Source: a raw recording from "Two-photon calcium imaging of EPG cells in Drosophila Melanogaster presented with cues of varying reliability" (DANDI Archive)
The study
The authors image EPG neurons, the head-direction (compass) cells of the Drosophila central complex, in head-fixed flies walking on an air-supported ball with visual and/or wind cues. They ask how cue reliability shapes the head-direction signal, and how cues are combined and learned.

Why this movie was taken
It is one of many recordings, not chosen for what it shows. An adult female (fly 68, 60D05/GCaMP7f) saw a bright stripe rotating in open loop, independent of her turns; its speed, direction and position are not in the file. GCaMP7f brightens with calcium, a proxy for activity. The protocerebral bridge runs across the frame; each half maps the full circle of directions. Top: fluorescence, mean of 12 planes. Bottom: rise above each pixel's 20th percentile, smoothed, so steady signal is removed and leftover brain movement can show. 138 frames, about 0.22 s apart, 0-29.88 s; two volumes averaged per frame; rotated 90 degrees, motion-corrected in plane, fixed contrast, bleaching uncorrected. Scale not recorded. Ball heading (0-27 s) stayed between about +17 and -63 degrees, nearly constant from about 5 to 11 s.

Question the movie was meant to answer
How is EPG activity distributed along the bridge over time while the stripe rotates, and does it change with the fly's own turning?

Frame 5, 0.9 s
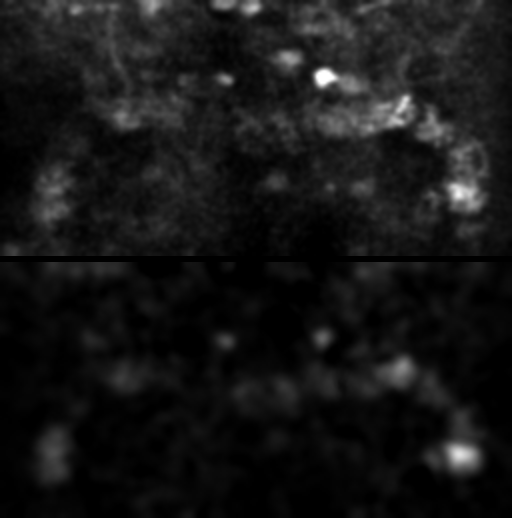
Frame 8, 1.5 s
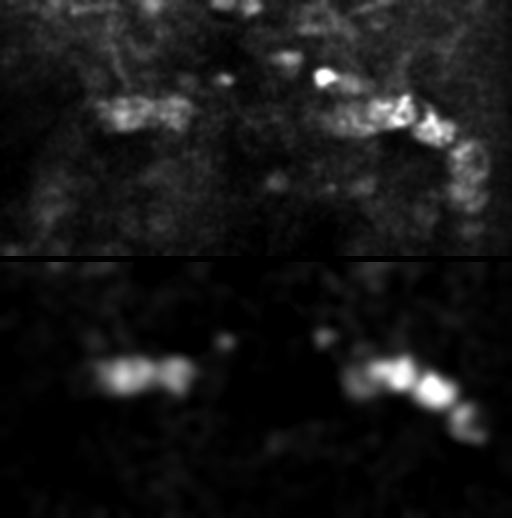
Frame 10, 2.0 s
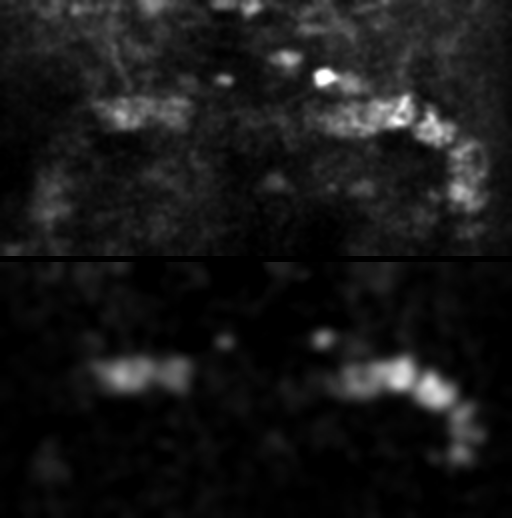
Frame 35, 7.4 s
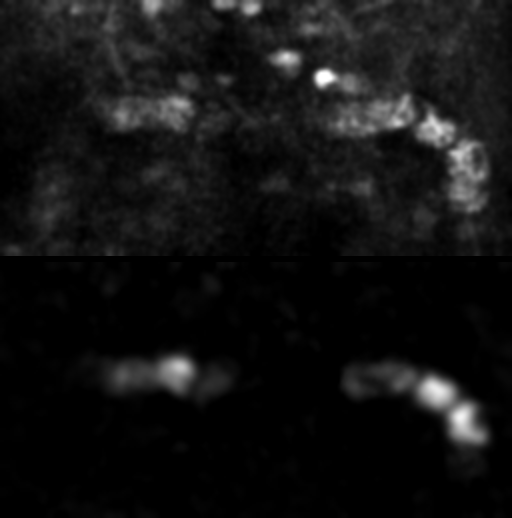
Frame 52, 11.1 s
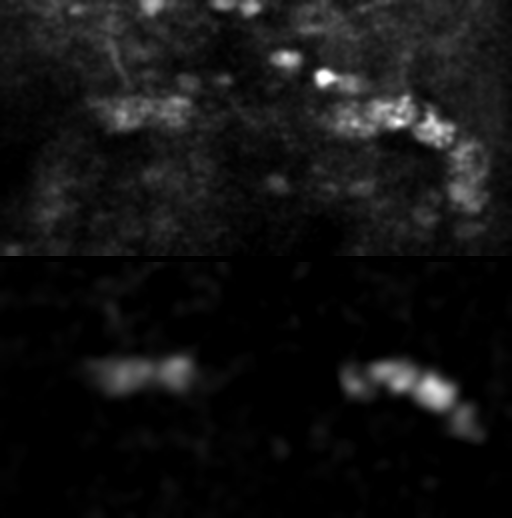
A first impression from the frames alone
Bump strength decays gradually over about five laps, then recovers within a single lap. Seen: successive mid-arm passes in the kymograph dim step by step from about 1.8 s to about 11.2 s, and the next pass, near 13.1 s, is abruptly bright. Later passes stay bright. Background: ball heading is nearly constant at 5-11 s and changes from 12 s. The notes link strength to movement, but the asymmetry of slow loss and fast recovery is not explained. Inference: an arousal or walking signal could restore EPG gain quickly while gain decays by slow adaptation or fading modulation at rest. The decline begins before the steady-heading period, so adaptation to a repeated stimulus interrupted by movement is another reading. A small depth shift at 12-13 s could imitate the step, because a spot in the lower corner away from the bridge also becomes visible by 14.4 s.

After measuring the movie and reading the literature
Compass signal dims then recovers, not gradually
While a stripe circled a fly, the activity peak in its compass neurons weakened around the time the fly stopped turning and grew again when it resumed, but the 'slow fade over five laps' appears only when one spot of the bridge is followed.

What cannot be tested here comes first: movement as the cause. The file gives net turning once a second, no forward speed and no single planes, and this movie holds one clear dip. Amplitude and turning correlate only weakly across 26 bins (rho 0.38; 4 of 25 circular shifts do as well).

What is seen: a bump of EPG activity circles the bridge every 1.9 s with a rotating stripe. At the first reader's line, passes fall from 297 to 203 units by 11.1 s, then jump to 336. One line confuses how strong the bump is with where it sits. None of 18 segments falls strictly over six laps, though 17 of 18 trend downwards. An amplitude that ignores position does not fall over the first 5 s (0.40, then 0.44), drops to 0.33 and stays at 0.32 until 10.3 s, then reaches 0.61. Thirteen of 18 segments share the drop and 18 of 18 the rise. The same fit recovers a simulated nine-second decay in 3 of 3 runs, but finds 0.4 s in the real data. So gradual loss with sudden recovery is not a bridge-wide property here. Differences under 1-2 s cannot be resolved.

The display could have contributed. The picture averages 12 planes and two volumes per frame; background falls about 10% early and two somata drift oppositely, so part of the early decline may be optical. Fine structure shows no break at 12-13 s. The clip is 30 s, so one dip may be an excerpt of slower variation.

The dip coincides with constant heading from 5 to 11 s. In 2 of 2 recordings of fly 63 the bump rises three- to fivefold when turning starts, and about 20 s of stillness in one brings little fading. Rec_15982114 agrees but with confounds; rec_15982000 loses height over several seconds after one stop (time constant 3.6 s), the one hint of slow loss. Rec_15982074 goes the other way (rho -0.30). Also against: brief still bins after 13 s stay high, and amplitude is higher after 13 s than before 5 s at similar turning.

The passages read in the source do not report this. The nearest paper, PMC9729112, already shows that bump amplitude rises with rotational speed, largely through ExR2 dopamine neurons; dopamine here is inference. Only stop and start kinetics would be new, and this movie does not establish them. My verdict: probably an ordinary case of known movement-dependent gain, with the five-lap decay mainly a product of the line chosen.

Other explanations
(a) True slow decay with fast recovery: the bridge-wide drop fits a step rather than a 9 s ramp. In favour: rec_15982000 loses height after a stop with a time constant of 3.6 +/- 0.4 s (2.9 +/- 0.4 from 22 s), rec_15982057 falls 0.20 to 0.12 over 0-5 s still, and 17 of 18 segment trends are negative. About 15%.
(b) Adaptation to the repeated stripe: amplitude does not fall over the first 5 s or from 6.4 to 10.3 s (slope -0.003 per s). About 7%.
(c) Focus shift: no break at 12-13 s in fine structure or background; somata that brighten also oscillate at the lap period. A partial optical contribution at 0-8 s is not excluded. About 5% as main cause.
(d) Spontaneous gain change unrelated to turning: not excluded by the shift test; about 15%, overlapping the movement account's shortfall.
(e) Bleaching: excluded as main cause, because brightness recovers.

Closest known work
PMC9729112 (opened, passages), the nearest. Same: EPG bump amplitude correlates with rotational speed (Fig. 4d,e), stated as confirming earlier reports; amplitude was measured per cue cycle (Fig. 3e); hyperpolarising ExR2 dopamine neurons nearly abolishes the correlation. Differs: the passages read give no stop and start time courses. Left as new: only those kinetics, which this movie does not establish.

PMC5440168 (opened, passages). Same: E-PG bump amplitude varies with angular velocity (Fig. 9D). Differs: ellipsoid body, two-colour.

PMC10881393 (opened, passages): excludes standing periods from analyses; no kinetics in the passages read.

PMC12321575 (source, opened, passages): cue effects, not movement.

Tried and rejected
Per-lap maxima at one location: mix height with position. Whole-bridge mean: shows the dip, diluted by baseline. Lap-period amplitude in rec_15982114 and rec_15982074: laps of 11-17 s are too slow. Frame-wise bump height in those two instead: rho 0.56 (0 of 25 shifts as large) and -0.30 (23 of 25), both confounded by bump position. Focus step at 12-13 s: not found. Correlation of amplitude with turning within the main movie: rho 0.38, not beyond shifts. Exponential fit to the one long stop: time constant 3.6 s. Six searches on movement and amplitude, stop and start kinetics or fading at rest gave no paper on those kinetics.

